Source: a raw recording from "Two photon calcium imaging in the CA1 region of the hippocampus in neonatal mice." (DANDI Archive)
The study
The authors image hippocampal CA1 in unanaesthetised, head-fixed mouse pups 5 to 12 days old and, in most sessions, record spontaneous movements at the same time. They ask how activity of pyramidal cells and inhibitory interneurons relates to the pup's own movements and whether this changes with age.

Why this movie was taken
It is one of many recordings of spontaneous activity, not chosen for what it shows, and may be uneventful. One grey panel shows two-photon GCaMP6s fluorescence in the CA1 pyramidal cell layer; brightening reports calcium rises. The sensor was delivered by AAV (synapsin promoter, ventricle injection at P0) to both pyramidal cells and interneurons; no marker separates them. No stimulus. Logged movements: long, 7.9-13.6, 32.3-47.3 and 55.7-59.5 s; unclassified, 18.7 s; twitch, 23.1 s. The clip runs 0-59.48 s, 170 frames about 0.35 s apart, each averaging 3 raw frames (8.53 Hz), so faster changes are blurred. Pixels are nominally 1 µm after 2x enlargement; edges trimmed, lightly smoothed, fixed contrast, gamma 0.8. The authors motion-corrected it, but movements can still shift the focal plane, and bleaching is uncorrected. The picture may be rotated or mirrored.

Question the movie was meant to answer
When and where do CA1 cells change in fluorescence, and does this bear any relation in time to the pup's movements?

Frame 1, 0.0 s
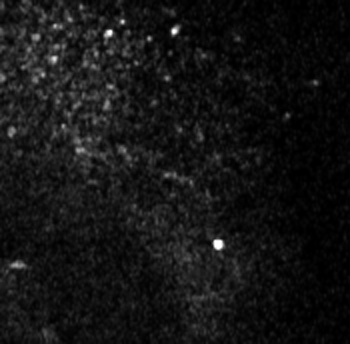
The tissue is the CA1 pyramidal layer of a nine-day-old mouse: tightly packed glutamatergic pyramidal cells, with GABAergic interneurons in and around them. When these neurons fire, calcium enters through voltage-gated channels and GCaMP6s brightens, then decays over roughly a second or more, so each transient outlasts its spikes. In young rodents, CA1 fires in intermittent synchronous bursts, and twitches can trigger them through sensory feedback relayed by entorhinal cortex. Other work places a change near this age: as inhibition onto pyramidal cell bodies matures, movement stops recruiting CA1 and starts to be followed by quieter activity. This recording can test which pattern this pup shows, at least loosely.

At the start the pup is in a logged rest, about 8 s before its first long movement, and the population looks mostly quiet. One part of the layer holds many dim, closely spaced spots, probably somata and pieces of neuropil, while elsewhere only isolated cells stand out. One compact, round cell far from that cluster is intensely bright; it may be firing, or may hold high resting calcium or excess sensor. A single frame cannot separate these, and dark regions may be silent, poorly labelled or out of focus.

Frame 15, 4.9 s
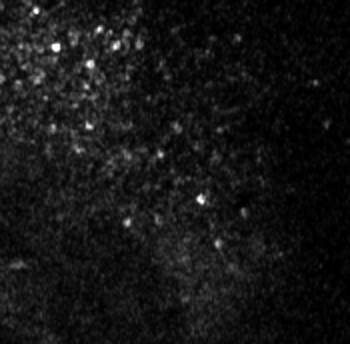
CA1 passes from the tail of one bout of activity into a new, loosely synchronous one, all within rest. Over the first 2.5 s the dense cluster dims and several of its bright cells fade, so my "mostly quiet" start was probably the decay of an event begun before the recording. The intensely bright cell also fades by 4.9 s, which favours a large calcium load, perhaps from a spike burst, over fixed excess sensor.

A few scattered cells brighten singly at 2.5-3.2 s. Between about 4.2 and 4.9 s, many more join, both in the cluster and far outside it. They stay in place and neighbouring cells hold their positions, so a focal shift is unlikely. Staggered recruitment suggests shared excitatory drive or local recurrent spread, though the movie cannot tell which. No movement is logged until 7.9 s, so logged movement feedback does not explain this bout.

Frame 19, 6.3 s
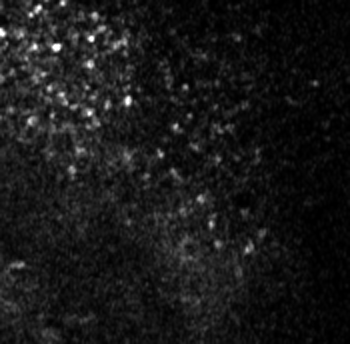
The bout keeps growing at rest, because CA1 recruits new cells faster than early members fade. Between 4.9 and 6.3 s the distinct bright spots rise from about 50 to about 64 and the whole field brightens by roughly an eighth, so somata and probably neuropil both contribute. Membership turns over meanwhile: several early cells decay by 6.3 s, including one in the lower part of the dense cluster and one isolated cell well outside it. New somata switch on mainly at 6.0 s, including two strong ones within or at the edge of the cluster, and more join by 6.3 s.

The brightest cluster cell stays bright in the same place throughout, which argues against a focal shift and suggests repeated firing or a saturated, slowly clearing signal. Abrupt onsets with slower fading fit brief spike bursts outlasted by GCaMP6s. This build-up over more than a second probably reflects successive volleys of input or recurrent recruitment, rather than one shared pulse. It still precedes the logged movement, though an undetected small movement remains possible.

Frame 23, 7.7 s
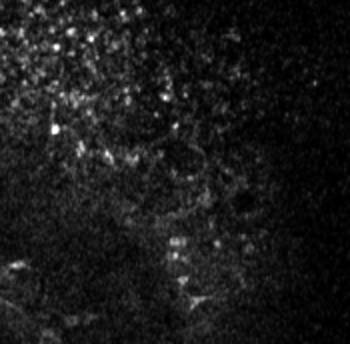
CA1 recruitment climbs steeply just before the logged movement at 7.9 s, and activity is now the strongest so far. From 6.3 to 7.7 s the distinct bright spots rise from about 64 to over 80, with the sharpest step in the last frame, and fluorescence rises both in the cluster and beyond it. One cell at the cluster's lower edge brightens strongly from 7.0 to 7.7 s, and a group of compact spots outside the cluster emerges from 6.7 s as several of their neighbours fade. The cell at the cluster's inner edge fades steadily, as a transient would. Because this rise grows out of the earlier rest bout, feedback from the logged movement cannot have started it; unlogged tensing or activity linked to motor preparation remains possible.

A triangular cell with processes brightens in steps from 7.0 s, as rising calcium would make it, but thin curved fibres appear abruptly at 7.7 s and some nearby spots look doubled, so a small local depth shift or jitter probably adds to the change. The elongated cell, a dark unlabelled void and two bright cluster cells hold their positions, and the fine background pattern changes no more than during the 4-5 s recruitment. A shift in focus therefore does not explain the overall rise.

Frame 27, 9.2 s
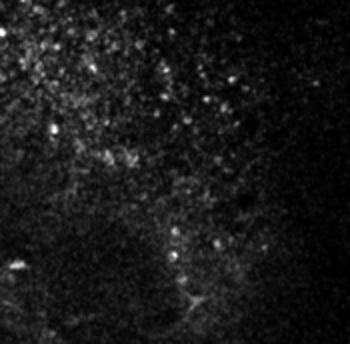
CA1 reaches a layer-wide peak of activity as the logged long movement starts at 7.9 s, then begins to decline. Whole-field fluorescence is highest at 8.1-8.4 s, about 60% above its level before the bout began, and the cluster and the cells beyond it rise together. The climb started nearly 4 s before movement, so the movement did not initiate it, though sensory feedback or a shared brain-state change could have added to the last step. Beyond the cluster, one compact cell brightens by 8.1 s and several more by 8.4 s, and most of these are weaker by 9.2 s, a time course that fits brief spike bursts. These onsets come too close to movement onset at this frame rate to order cause and effect.

Depth changes probably contribute a little. Thin curved fibres vanish within a frame or two, and a pair of cells above the triangular one gives way to a single neighbour by 8.8 s. The brightest cluster cell and the elongated cell far from the cluster stay in place, so any shift is small or uneven.

After 8.4 s the cluster dims as few new cells replace those that fade. Movement-related inhibition could contribute, but calcium clearance after the bout explains it equally well.

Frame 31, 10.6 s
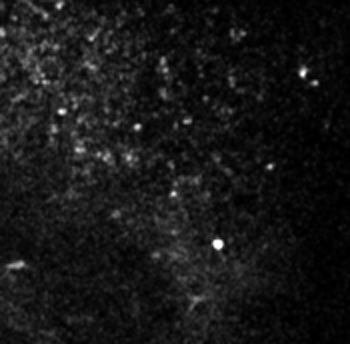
CA1 recruits a second, smaller set of cells about a second and a half into the movement, and then the population signal starts to fall. Around 9.5-9.9 s more than a dozen cells brighten within two or three frames, briefly restoring the number of active cells to about its level at movement onset. An isolated cell beyond the cluster brightens clearly at 9.5 s and grows brighter through 10.6 s, longer than one brief spike burst would easily explain, so it probably fires repeatedly. Inside the cluster, one soma rises from 9.5 s and stays bright. Two peripheral cells turn on by about 10.2 s. Their timing would allow movement feedback to help, but the bout was already large, so these cells may be its late members.

From 10.2 s few new cells appear and the layer dims as a whole. The cluster's long-bright cell finally fades, and a short column of three cells above the triangular cell fades over about a second, as clearing calcium would. The triangular and elongated cells remain in place, which favours real transients, although a streaky background at 9.5 s and a fibre emerging in the cluster suggest some motion or depth drift.

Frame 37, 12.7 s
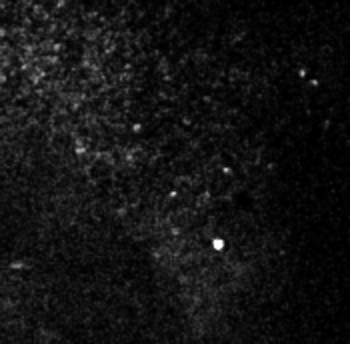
CA1 recruitment almost stops while the logged movement continues, and calcium from the large bout clears. From about 10.9 s hardly any new cell switches on, and by 12.7 s whole-field fluorescence has fallen close to its pre-bout level. One cluster soma dims steadily from 10.6 s and is lost in the background by 12.7 s, while the short column beyond the cluster and a peripheral cell also weaken. Fading over one to two seconds fits calcium clearance and GCaMP6s decay after firing stops or slows.

A few cells differ. The intensely bright isolated cell stays at the display's ceiling, suggesting continued firing or slow clearance, and a cell at the cluster's inner edge stays bright, though weaker after 12.0 s. At 12.7 s, one cell beyond the cluster brightens and a neighbour recovers, too late to judge as transients.

The triangular cell fades, faintly returns at 12.0 s and is lost again, so focus probably still wavers and explains some of the dimming. A stop in recruitment during movement is what movement-related inhibition would produce, but reduced excitatory drive or the natural end of the bout would look the same.

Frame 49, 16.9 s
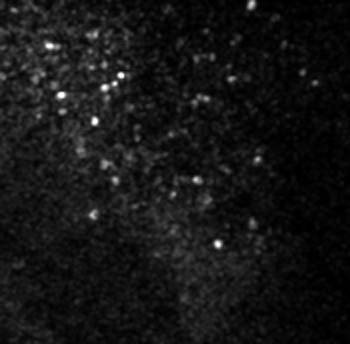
Once the logged movement ends at 13.6 s, CA1 enters a new bout, which builds cell by cell over about three seconds of rest instead of igniting as one volley. The inner-edge cell strengthens from 13.4 to 14.1 s and a close neighbour follows, peaking later; both have largely faded by 16.9 s. Cluster somata join from 14.1 s, with more by 15.5 s, while separate cells also switch on well outside the cluster. By 16.9 s one cluster cell has dimmed just as its neighbour brightens, and two cells beside another active soma have come on.

Several cells hold their positions throughout, so this turnover is mostly real firing, though slight focus drift could add to it. The isolated bright cell slowly dims, suggesting its firing is easing.

Quiet late in movement, then recruitment in rest, fits release from movement-related inhibition or a loss of drive that recovers. A spontaneous burst that happens to follow movement is equally possible, since a similar bout arose in the earlier rest.

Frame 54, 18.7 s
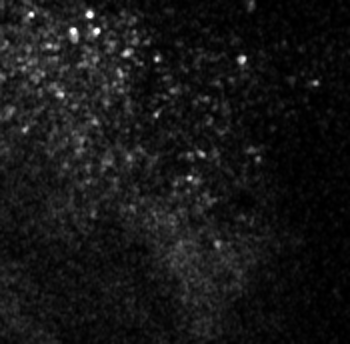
CA1 hands the rest-period bout from one set of cells to another: the first set's calcium clears over one to two seconds while a new group fires. From 16.9 to 17.6 s, three neighbouring cluster somata and a fourth below them fade together in place, so they probably stopped firing at about the same time. Isolated cells far from the cluster also dim.

The new recruitment is more abrupt. Two somata in another part of the cluster brighten within one frame at 17.9 s, two nearby join by 18.3 s, and a separate cell beyond the cluster strengthens from 18.3 to 18.7 s as smaller ones appear. This spread over less than a second fits a shared burst of input or local recurrent excitation. Fixed neighbours favour real transients, although a brief V-shaped fibre hints at slight focus drift.

The first onsets lead the logged 18.7 s movement by about 0.8 s, so its sensory feedback cannot have started them. Spontaneous firing, an unlogged earlier movement or activity linked to motor preparation remain possible.

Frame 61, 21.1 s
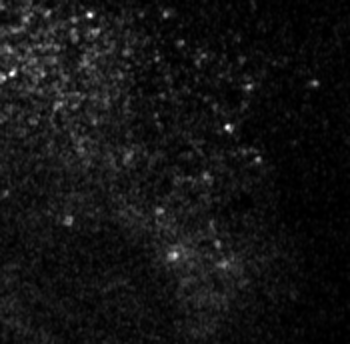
CA1's rest-period bout reaches its height around the 18.7 s movement, then winds down, with no layer-wide surge. About half a dozen more cells brighten by 19.0 s and a few at 19.4 s, including one at the cluster's far margin, one lower in the cluster and one well beyond it. Sensory feedback could have helped recruit them, but the bout was already under way and recruitment runs at a similar pace just before, so they may simply be late members. Whole-field fluorescence declines steadily from 19.0 s.

The pair of cluster somata recruited around 17.9 s, and the strong cell beyond the cluster, then fade over one to two seconds, as clearing calcium would. One cluster cell stays bright throughout, probably from continued firing.

New transients then start separately: a compact cell far below the cluster is bright by 20.4 s, another beyond the cluster by 20.8 s, and several weaker ones by 21.1 s. Fixed landmarks rule out a large shift, though small depth changes could add to this turnover. Fading after movement could reflect inhibition, but ordinary decay suffices.

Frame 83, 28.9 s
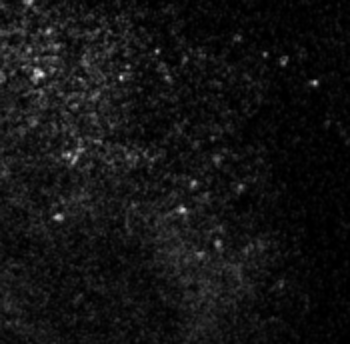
CA1 settles into sparse firing, recruits a few cells around the 23.1 s twitch, and later begins a new scattered recruitment in rest. By 22.5 s most transients active at 21.1 s have decayed, although one cell below the cluster is bright. A strong cluster soma and a cell beside the isolated one begin brightening at 22.5 s, and the soma is already near its peak in the frame that starts at 22.9 s, so the twitch probably did not start them. One cell beyond the cluster and another below it switch on mainly at 23.2 s, soon enough after the twitch for sensory feedback to have helped. So few cells could equally be firing spontaneously, and the twitch drives no layer-wide burst.

The outlying cell fades by 25.0 s, while the cluster soma lasts until about 26.4 s, probably through repeated spiking. A second small scatter of cells joins at 24.6-25.3 s, late for direct feedback from so brief a movement. A cell below the cluster dims at 26.4 s and recovers by 27.5 s, consistent with renewed firing, and another nearer the isolated cell switches on at 26.4 s and stays bright. The layer is otherwise quiet at 27.5 s.

By 28.9 s cluster somata and several separate cells have brightened, over 3 s before the next logged movement. Fixed landmarks favour real firing, but a forked, process-like structure also appears, so slight focus drift may contribute.

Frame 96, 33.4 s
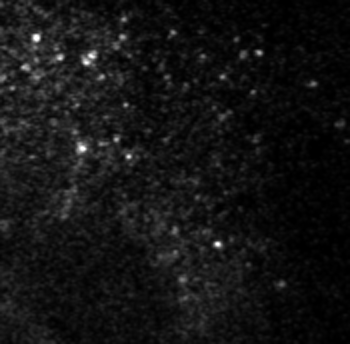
CA1's rest-period firing continues as small, successive groups, then many more cells appear within about a second of the long movement that starts at 32.3 s. The recruitment seen at 28.9 s is brief: the cell below the cluster and several outlying cells dim by 29.6 s, and the forked structure fades more gradually. By 31.0 s, still at rest, a cluster soma and two neighbours beyond the cluster are newly bright. They decay over the next two seconds while other cluster somata join at 32.0 s, so this firing precedes the logged movement.

At 32.7 s there is no surge, but cells switch on from 33.1 s, and by 33.4 s a close pair, several other cluster somata and scattered outlying cells are bright. The delay would allow sensory feedback to recruit them, though a spontaneous bout could coincide. Unlike the first movement, this one begins in a fairly quiet layer. Several cells hold position, favouring some real firing. However, the fine background pattern changes more here than across any earlier bout, the background turns streaky and a diffuse strip appears, perhaps a process of the bright soma above it. Movement has therefore probably shifted the tissue in depth, which may have inflated the apparent recruitment.

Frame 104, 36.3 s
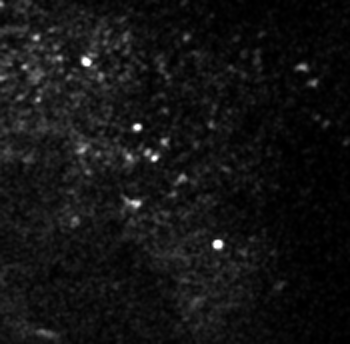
During the long movement, CA1 carries on the recruitment seen at 33.4 s as a staggered sequence of single cells, while the earlier group decays. The pair splits: one soma brightens by 33.8 s and stays intense, while its partner fades by 35.9 s. The isolated cell far from the cluster also climbs to the display's ceiling by 34.5-34.8 s and remains there. Both probably fire repeatedly, though slow calcium clearance contributes.

Other cells join in turn: one below the cluster at 34.5 s, fading within about 1.5 s, another at 35.2 s, and small neighbours at the cluster's inner edge at 35.9-36.3 s. Such spacing argues against one movement-locked volley; continuing feedback or spontaneous drive could produce it.

The strip fades by 34.5 s while a process-bearing cell and a V-shaped fibre emerge together, suggesting a depth change. However, the persistent cells suggest that at least part of the 33.4 s recruitment was real. Movement does not silence this layer, though inhibition could still limit how many cells fire.

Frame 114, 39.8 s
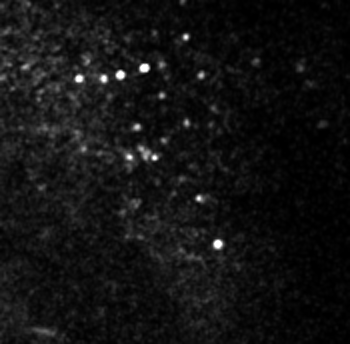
Midway through the long movement, CA1 recruits a small local group of neurons while the rest of the layer stays sparse. One bright cluster soma has faded by 38.0 s as a row of four others comes on nearby. One of them flashes at 37.7 s and dims; the cell at one end switches on at 38.0 s; the first brightens again by 38.7 s, and the remaining two by 39.1 s. All four stay bright through 39.8 s, consistent with sustained spiking or summed, slowly clearing calcium. They do not activate in spatial order, so shared excitatory input or local recurrent drive fits better than a wave passing cell to cell. This starts over 5 s after movement onset, so it is not an onset response, though feedback from individual limb movements within the bout could contribute.

The process-bearing cell below the cluster switches between a compact and a drawn-out shape from frame to frame. It is compact at 37.0 and 38.0 s, when the whole field also dims for a single frame, so depth wobble or motion probably explains those changes. The row instead rises and persists across later frames, favouring real firing. The isolated cell remains at or near the ceiling.

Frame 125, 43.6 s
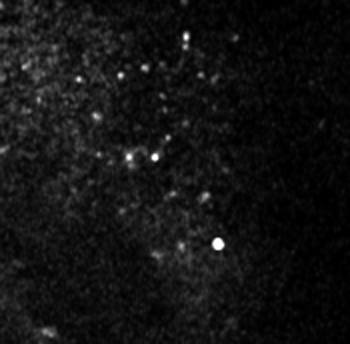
CA1's small row of co-active neurons falls quiet while the long movement continues, and few cells replace it. The four cells start to decline within about 1.5 s of one another but not in step: the second cell from the outer end dims first and is nearly lost by 42.9 s, while the other three fade more gradually and remain faintly visible at 43.6 s. This decay over 2-4 s fits firing that stops or tapers, with large calcium loads clearing slowly. Since movement persists, it alone does not sustain their firing.

A separate cluster soma brightens from 42.9 s, and a small partner appears beside a peripheral cell from 41.5 s. The isolated cell's saturated disc widens, so its calcium is probably still rising, which favours continued firing over slow clearance.

Two cells at the cluster's inner edge stay bright in place, but the small structures between them thin into a fine arc, and a compact cell near the isolated one fades, looks split and becomes elongated. Slow depth drift may therefore contribute to some fading and new appearances.

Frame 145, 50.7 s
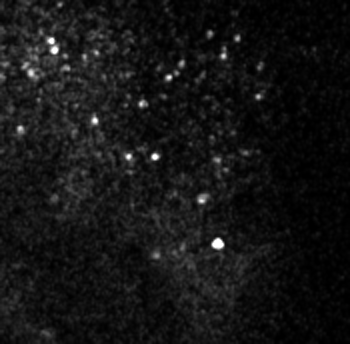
CA1 fires in small groups late in the long movement, quietens around its end, then recruits a wider, more nearly simultaneous group in rest. The row finishes fading as a cell beyond the cluster and another near the isolated cell brighten by 44.7 s. Cluster somata, including a strong one at its far margin, join by 46.1 s, so movement still does not silence the layer. Most then decay through 48.2-49.6 s, spanning the 47.3 s movement end.

Between 49.6 and 50.7 s, a close pair of cluster somata and about a dozen scattered cells brighten, while the far-margin cell recovers in place, suggesting renewed firing. This fits shared excitatory input or recurrent recruitment, over 2 s after movement ends and 5 s before the next. It again resembles post-movement rebound, but spontaneous bouts also arise without preceding movement.

The two steady inner-edge cells argue against a large focal shift, though faint strands near the isolated cell allow slight drift. Their persistence suggests ongoing firing or high resting calcium.

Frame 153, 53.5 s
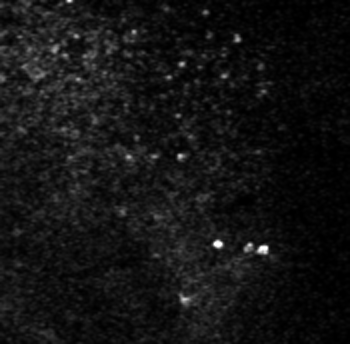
CA1 sustains its rest-period bout for almost two more seconds by recruiting a second set of neurons as the first fades, and then activity drops quickly. The close pair of cluster somata and a soma toward the inner edge fade in place over one to two seconds, as calcium clears after firing. Over 51.4-53.1 s about as many cells switch on as in the first wave: small cluster somata and scattered outlying cells join, and a third cell lights up at 52.1 s beside the two inner-edge cells. The number of active cells therefore peaks only around 52-53 s. This staggered turnover again fits successive input or local recurrent drive more than one shared pulse.

By 53.1 s, two cells beside the isolated bright cell are visible; one becomes intense by 53.5 s while its partner changes less, which favours a real spike burst. A process-bearing cell also appears by 53.1 s as the background becomes streaky and the inner-edge pair dims, so motion or a depth shift may contribute to both losses and appearances. The isolated cell's saturated disc shrinks, suggesting easing calcium. All this precedes the next logged movement by over 2 s, though unlogged motion is possible.

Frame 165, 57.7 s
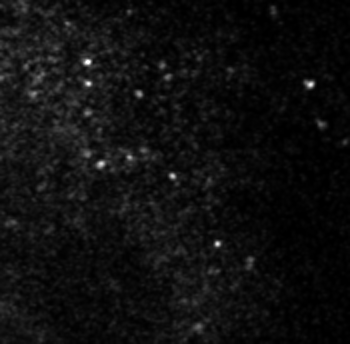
CA1 falls quiet before the last long movement begins at 55.7 s, then recruits scattered cells one to two seconds into it. During rest, one more neuron beside the isolated bright cell fires abruptly at 53.8 s; it and the earlier burst cell then fade over about two to three seconds, as large calcium loads clear. The inner-edge row is also nearly lost by 55.6 s, so the quiet starts before logged movement and cannot be a response to it.

At 56.3 s there is no surge. At 57.0 s a few cells brighten, including one between the cluster and the isolated cell, and at 57.4 s several cluster somata join. This lag resembles the second long movement and would allow sensory feedback, but a spontaneous bout remains possible. One far outlying cell was already emerging by 54.9 s.

As at the start of the second movement, the fine background pattern changes markedly from about 56 s, and the whole field dims for a single frame at 57.7 s, so the tissue is probably moving in depth. The isolated cell stays in place and dims to 56.7 s, then brightens by 57.4 s and drops with the whole field. Depth shifts therefore probably inflate some of this turnover.

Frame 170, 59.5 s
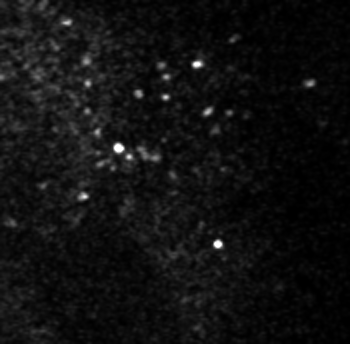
CA1 keeps recruiting neurons through the last long movement, in overlapping groups. Two cluster somata active at 57.7 s are still bright at 58.1 s and then fade over about a second as calcium clears. Meanwhile two others beyond them and one lower in the cluster switch on at 58.1 s, peak by 58.4-59.1 s and persist. A further soma appears at 58.8 s and saturates by 59.1 s, consistent with a strong spike burst, while a small outlying group joins. The isolated cell nearly halves and recovers between single frames, too fast for GCaMP6s decay and partly in step with dips across the field, so its end brightness does not show renewed firing.

Onsets spread from 2.4 to 3.4 s into movement fit continuing feedback or spontaneous drive, rather than one onset-locked volley. The flickering signals point to depth wobble, but most somata stay in place.

Over the minute, CA1 was active in both rest and movement, with no fixed response. The largest bout began nearly 4 s before the first long movement, peaked at its onset and died away during it; in the other two, recruitment followed onset by about one to two seconds. Three movements are too few to establish coupling, and any quiet after this last one goes unrecorded.

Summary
CA1 pyramidal cells and interneurons fire in response to excitatory input and local recurrent drive. Each spike burst lets in calcium, which GCaMP6s reports for a second or more. In this pup, firing came as loose, staggered bouts of changing cells, never one single-frame flash. The largest bout began in rest at about 4.2 s and grew across the layer, peaking at 8.1-8.4 s, just as the first long movement began (7.9-13.6 s). A second set of cells joined at 9.5-9.9 s; recruitment then nearly stopped, and the layer was quiet by 13.4 s. Recruitment rebuilt in rest to a smaller peak around the 18.7 s movement. Only a few cells brightened around the 23.1 s twitch, some of them beforehand, and another scattered group appeared at 28.9 s, in rest. In the second movement (32.3-47.3 s), many cells appeared from 33.1 s, and a row of four was co-active around 39-40 s. Quiet around 48-49 s preceded a rest bout from 50.0 to about 53 s. After further quiet at 55.6 s, recruitment returned from 57.0 s, within the third movement. Depth shifts probably inflated some of the turnover, most clearly at the start of the second and third movements.

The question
The movie answers partly. Where and when is reasonably clear: single somata throughout the dense cluster and well beyond it brighten in both rest and movement, with the widest recruitment at 7.7-9.9 s. The relation to movement is not settled. The first long movement began at the peak of a bout that had been building for nearly 4 s, so movement did not start it, although feedback could have added to it. Recruitment followed the second and third movements by about one to two seconds (33.1-33.8 and 57.0-57.7 s), but the tissue probably also moved in depth at those times. Activity was low at the end of the first movement and just after the second, and rebuilt in rest each time; movement-related inhibition could do this, but so could the natural end of a bout. The bouts at 4.9, 28.9 and 50.7 s arose in rest, and the one around 17.9 s led the 18.7 s movement. The twitch had no clear population effect, which is weak evidence: even direct somatosensory stimulation evoked a hippocampal response in only about a third of trials in anaesthetised rat pups (PMC10217913). Three long movements and one twitch cannot separate coupling from coincidence.

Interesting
1. The isolated bright cell changes over many seconds: near the display ceiling in the later part of the first movement and from 34.5 s in the second, staying bright until after 50 s, and weak at 21.1 s. It could be an interneuron or pyramidal cell with movement-related firing. Confidence is low, because it was also bright in rest at 0.0 s and its late changes partly follow dips across the whole field. Longer recordings with an interneuron marker and unsaturated traces would test this.

2. Four neighbouring cluster somata rose out of spatial order, stayed active together around 39-40 s, then faded while movement continued. They may share input or form a local assembly. I am fairly confident of the co-activity, but not of its cause. Repeated co-activation compared with shuffled traces, then targeted photostimulation, would test it.

3. Two cells at the cluster's inner edge recur, while many others appear only briefly. One is bright from about 9.9 to 15 s and again from 35 to 41 s; its neighbour is moderately bright at 10.6 s, strong from about 37 to 50 s and raised again at 59.5 s. They may be frequent participants, or simply express more sensor or stay in focus. Confidence is moderate for recurrence and low for any special role. Volumetric imaging with a calcium-independent reference label would help.

